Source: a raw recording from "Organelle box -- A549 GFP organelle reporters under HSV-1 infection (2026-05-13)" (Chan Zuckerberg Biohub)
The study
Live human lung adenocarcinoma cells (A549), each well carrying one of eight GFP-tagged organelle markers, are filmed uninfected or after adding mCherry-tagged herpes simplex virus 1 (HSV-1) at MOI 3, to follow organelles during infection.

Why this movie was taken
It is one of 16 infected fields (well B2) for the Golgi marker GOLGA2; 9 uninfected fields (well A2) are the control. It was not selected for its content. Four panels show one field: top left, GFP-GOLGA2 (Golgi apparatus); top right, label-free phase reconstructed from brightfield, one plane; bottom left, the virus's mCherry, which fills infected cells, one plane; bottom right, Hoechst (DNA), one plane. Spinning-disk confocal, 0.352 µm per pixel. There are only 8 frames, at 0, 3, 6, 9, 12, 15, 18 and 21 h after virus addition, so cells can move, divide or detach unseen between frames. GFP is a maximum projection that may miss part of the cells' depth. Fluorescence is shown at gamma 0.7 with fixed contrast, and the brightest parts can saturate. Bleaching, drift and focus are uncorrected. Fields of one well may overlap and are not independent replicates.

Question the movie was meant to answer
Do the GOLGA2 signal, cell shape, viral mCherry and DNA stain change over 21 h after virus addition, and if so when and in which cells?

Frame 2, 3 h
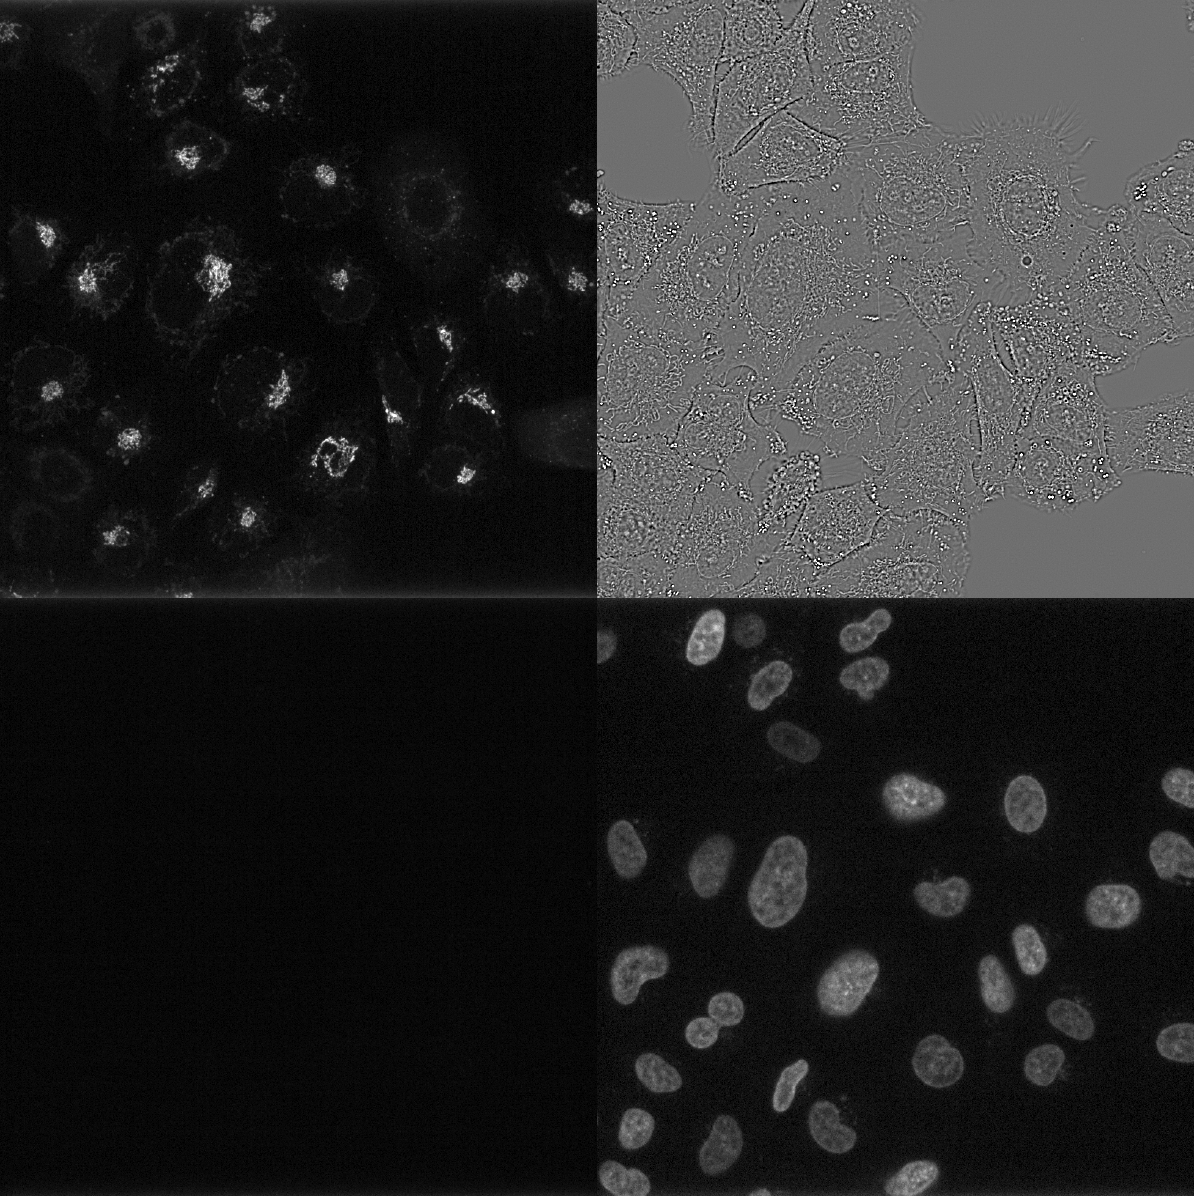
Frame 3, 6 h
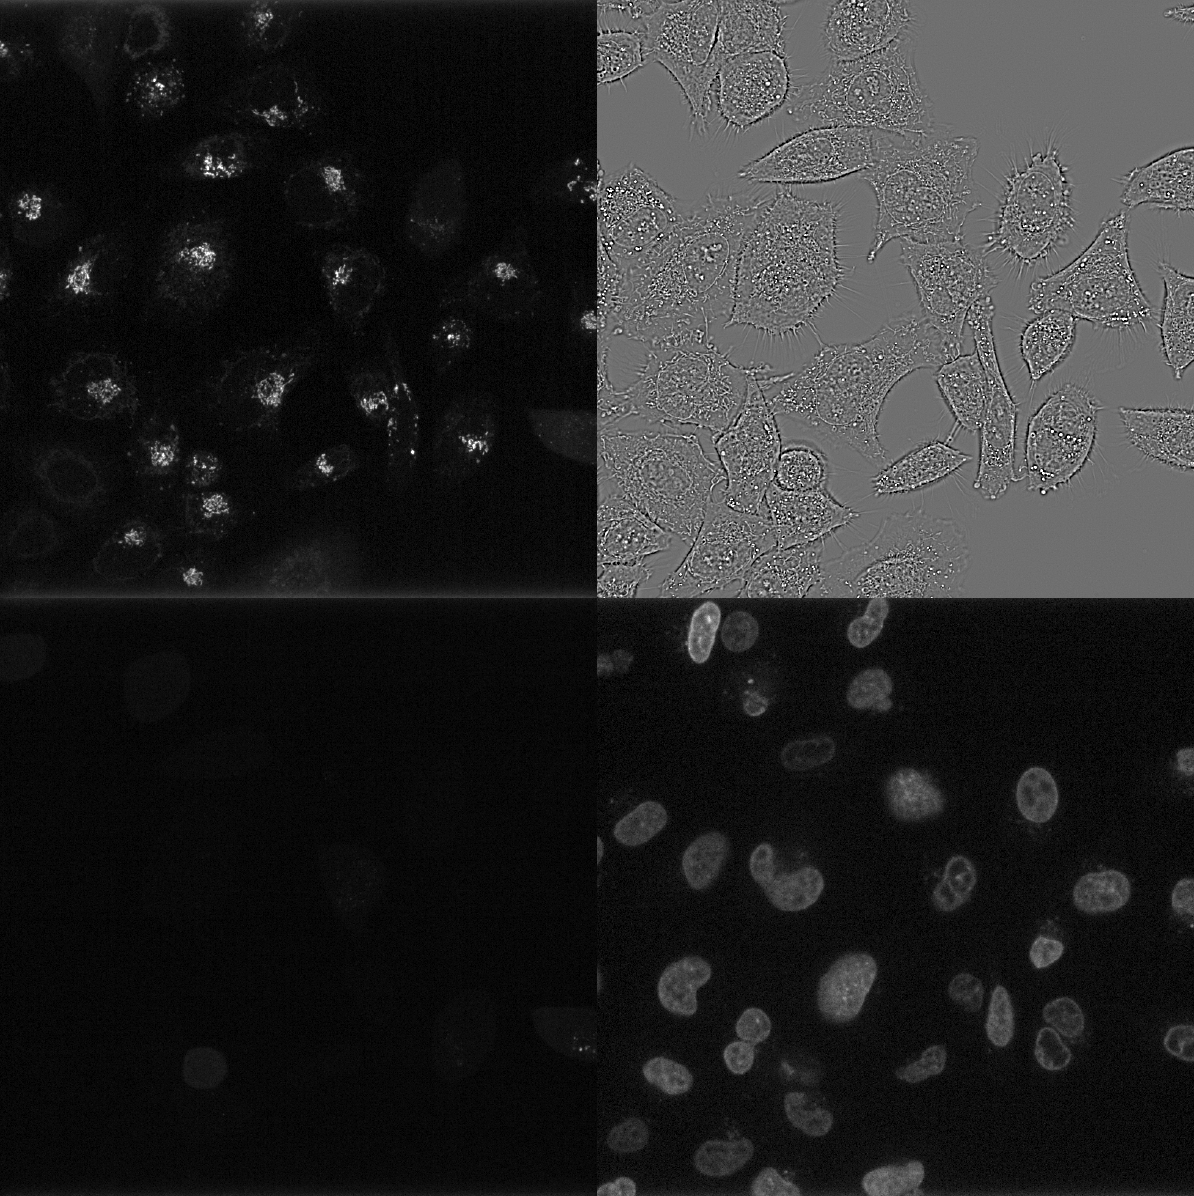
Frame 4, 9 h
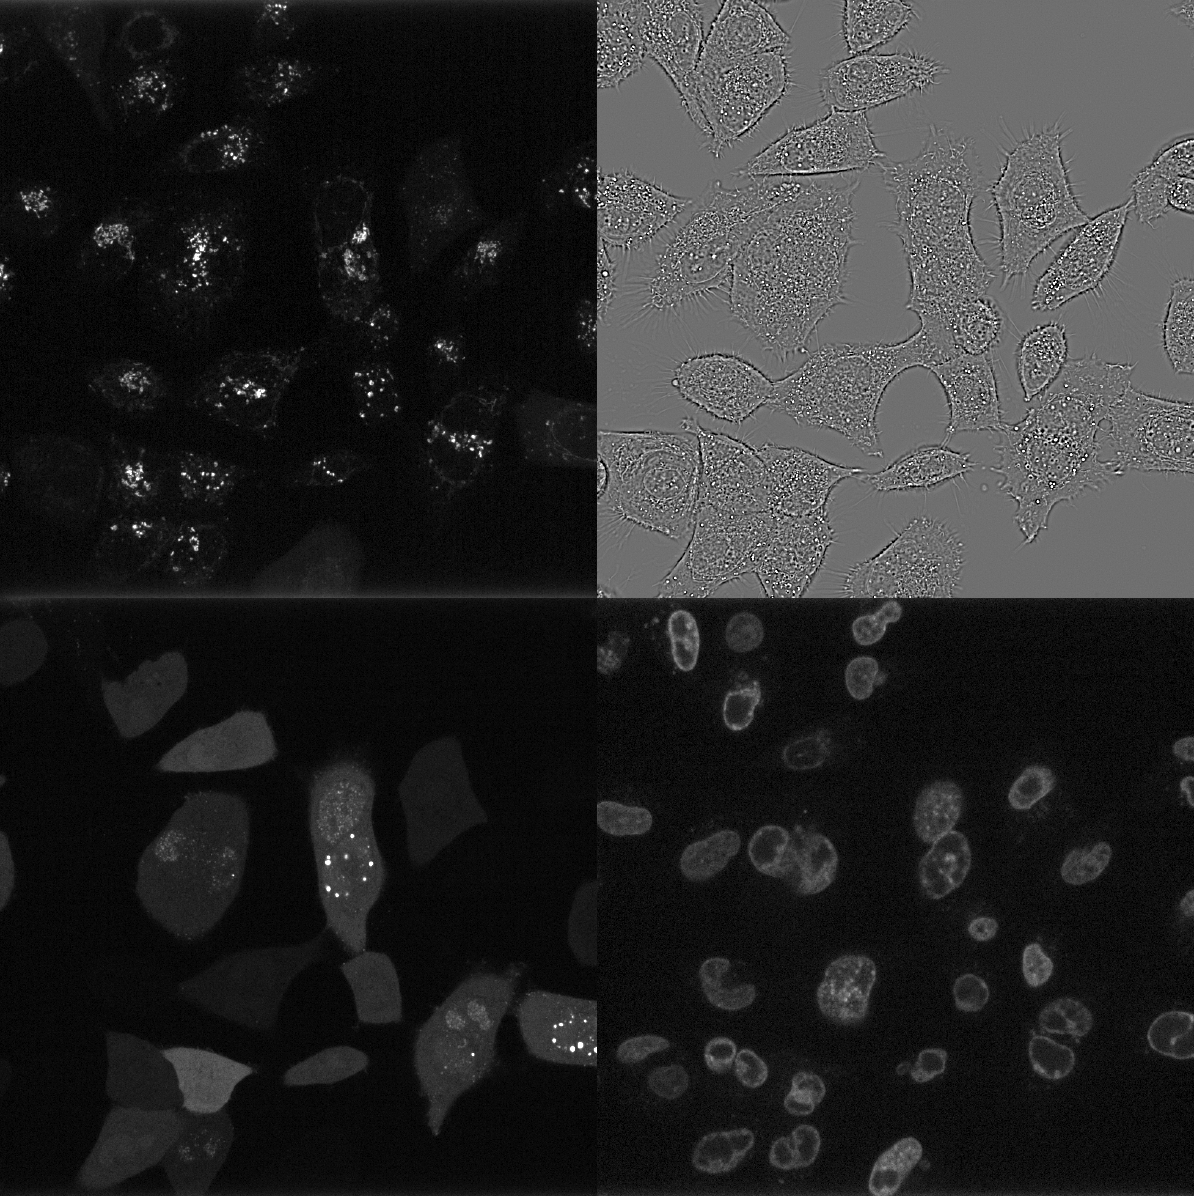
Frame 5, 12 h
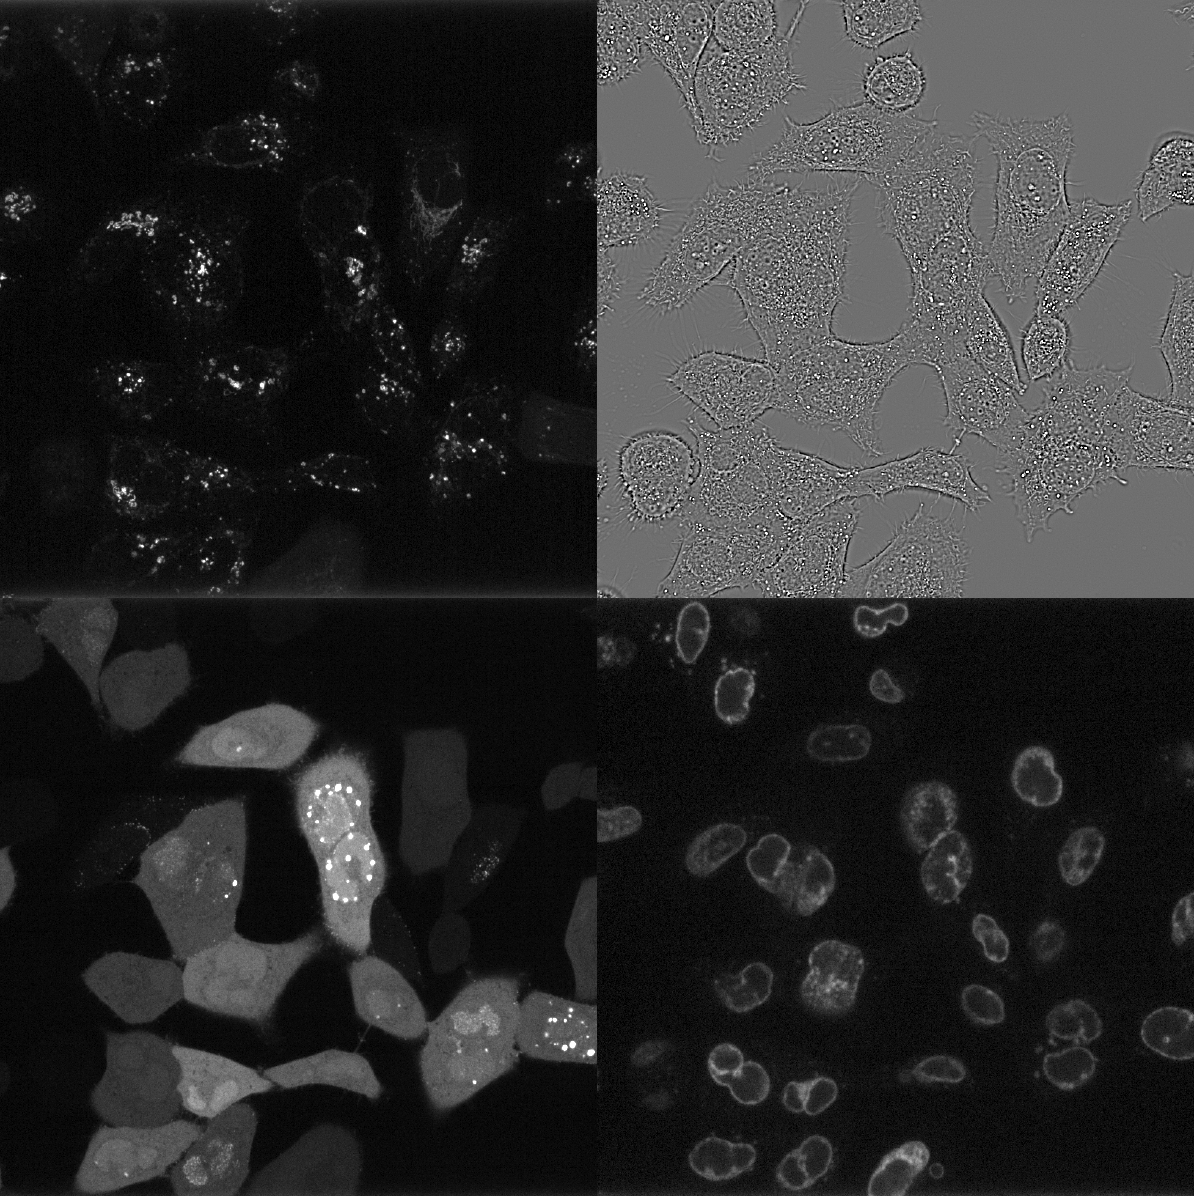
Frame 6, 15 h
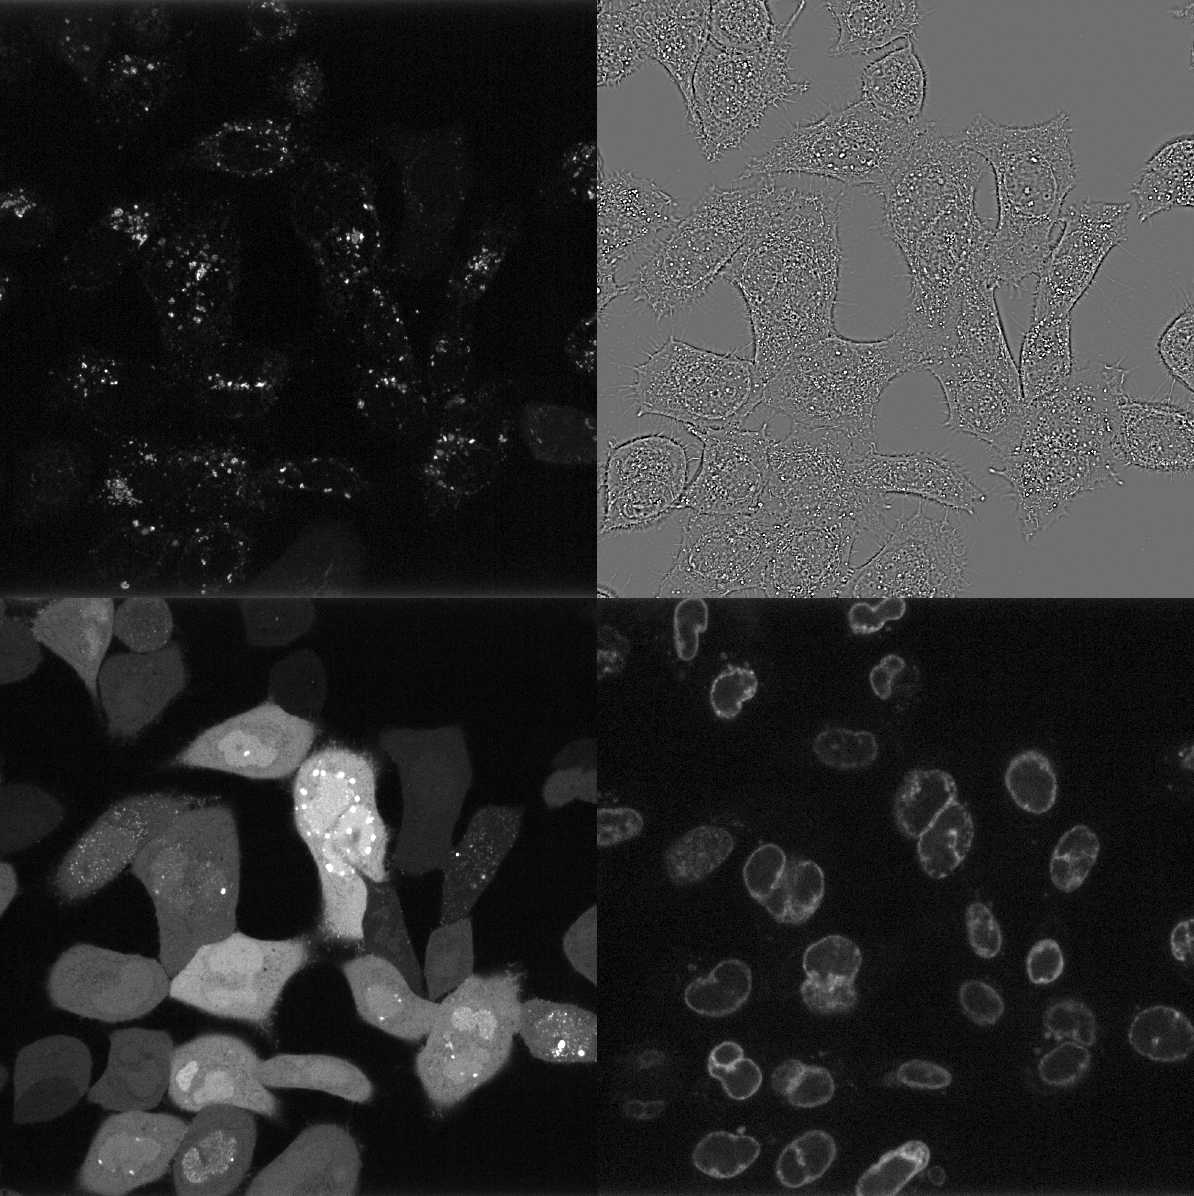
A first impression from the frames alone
Cells contract early, ahead of detectable reporter expression, and many spread again. Seen: cell cover drops from about 81% at 3 h to 70% at 6 h, when only about 12 cells show any mCherry. Some retracted cells are mCherry-negative, and several rounded cells later flatten while staying infected. Compared uninfected fields filled their gaps instead. Known: alphaherpesvirus US3 and entry signalling can alter actin and adhesions. Inference: the cells pass through a transient contractile state near the start of viral expression, distinct from late cytopathic rounding. Reversal during ongoing infection is the least expected part.

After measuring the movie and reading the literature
Infected cells shrink, and some spread again
In one well of lung cells given herpes simplex virus, half of the tracked infected cells (21 of 42) shrank by 30% or more, typically around when the virus's red reporter first became visible, and some then partly flattened again while infection carried on, whereas sheets of uninfected cells kept spreading.

Infected A549 cells withdraw their edges early, and some then spread again. In the main field cover is steady at 79.5% to 3 h, falls to 69.8% at 6 h and 66.7% at 9 h, then creeps back to 73.6%. Retraction fibres cross the new gaps, so edges really moved. Both other infected fields dip; only one regains cover. Three uninfected fields only fill in. A correction to the first reader: several narrow cells called negative at 6 h carry faint mCherry, although cell E is truly negative.

The decisive controls are missing: no mock inoculum, inactivated virus or mutant was filmed, and there is one infected well. What can be asked is whether shape follows each cell's own infection. Across 42 tracked infected cells, the time of smallest area follows mCherry onset (Spearman 0.44, permutation p=0.002) and lies within one frame of it in 34 of 42, against 26.7 expected. It came before onset in 18, at it in 13 and after it in 11. Of 28 cells with later onset, 11 were already contracted in their last negative frame, against 9% of sham-dated controls. My first outlines used mCherry, which could have faked this; without it nothing changed. With the crudest outlines the link weakens (0.38, p=0.019) and nearly vanishes in field B_2_1 (0.03).

Respreading is the weaker half. Contraction followed by regain occurs in 14 of 42 infected cells against 4 of 41 controls (p=0.015), but 10 against 3 (p=0.067) with the crude outlines. It is visible by eye in cells A to D, which flatten while still infected, though none regains its earlier area and cell E barely grows. Division is unlikely: the main field's nuclear count is flat and A and B keep interphase-like nuclei.

Processing is unlikely to explain the retraction: controls with the same single phase plane and fixed display go the other way. Three-hour sampling could hide order, and 'ahead of the reporter' may mean only ahead of slowly maturing mCherry. Contractility, US3 and adhesion are untested.

The record has no paper. Vaccinia is known to shrink and recover cells and is cited as rounding them early and flattening them late (PMC6249643); HSV-1 has a biphasic actin response, up at 6 h and down at 12 h (PMC13431605). I did not find this shape sequence described for HSV-1, within ten word-matched searches covering part of the literature. Next: ten-minute imaging with mock, UV-inactivated and US3-null virus, aligned to an immediate-early reporter.

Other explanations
1. Shared clock-time response to inoculum, medium or entry signalling. A purely synchronous dip is disfavoured by the onset-shifted minimum (p=0.001-0.019 by outline method) and by A and B being flat at 6 h and round at 12 h. A synchronous part at 6 h cannot be excluded without mock inoculum. About 15%.
2. Early cytopathic rounding without a true respreading phase; regain is segmentation noise or settling. For it: regain p=0.067 with simple outlines, no cover regain in B_2_1, E regains 13%. Against it: A, B, C and D visibly flatten while still infected, and 14/42 v 4/41 (p=0.015). About 35% as an account of the respreading half; it does not dispute the retraction.
3. Mitotic rounding and respreading. The main field's nuclear count is flat (33-37), other infected fields show no growth, and A and B keep interphase-like nuclei. About 2%.
4. Focus, one-plane phase or threshold artefact. Retraction fibres, mCherry outlines and all but the loosest mask agree; controls imaged the same way rise. About 3%.
5. Signals from infected neighbours. Possible for mCherry-negative cells at 6 h; the 7 named cells all became positive later. About 5%.

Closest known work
Nearest: PMC6249643 (opened). Live label-free imaging of vaccinia-infected cells shows shrinkage and recovery cycles, and cites vaccinia rounding early and flattening late. Same kind of behaviour, different virus, and volume rather than spread area; for HSV-1 it reports CPE from 8-10 h and no recovery in the passages read.
PMC13431605 (opened): HSV-1 F-actin is biphasic, up 47% at 6 hpi and down 46% at 12 hpi by flow cytometry, linked to US3. Timing is compatible; it measures bulk actin, not shape, with no live tracking in the passages read.
PMC7948757 (opened): staged HSV-1 reporter in fibroblasts; rounding starts with the late gC reporter; no respreading in the passages read.
PMC5215335 (opened): pUL7-pUL51 stabilises focal adhesions and delays rounding; a candidate for regained spreading, not a test.
PMC5676043, PMC5671993 (opened): single-cell HSV-1 onset timing and its spread; no contraction-respread cycle in the passages read.
PMC10385634 (abstract only): ICP4-associated Rap1b activation begins early.
Left as new: single-cell alignment of HSV-1 retraction to reporter onset, and partial respreading in a minority of cells.

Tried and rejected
Loosest phase mask underestimates cover loss. A first mCherry measure with cell-free background failed in confluent controls (SD 1.9) and was replaced by per-pixel subtraction of the 0 and 3 h frames (SD 0.52). Medians over all loose tracks mix edge cells. Nuclear area is confounded by later nuclear swelling. A leak of mCherry into the area outline was tested and excluded. Nearest-nucleus outlines gave weaker results, reported above. Overlap of infected fields: nuclear-image cross-correlation 0.07-0.10 against 0.21 for one field 3 h apart, so no large overlap is evident, but a small one is not excluded. On-figure mCherry labels in a check were unreadable and not used.

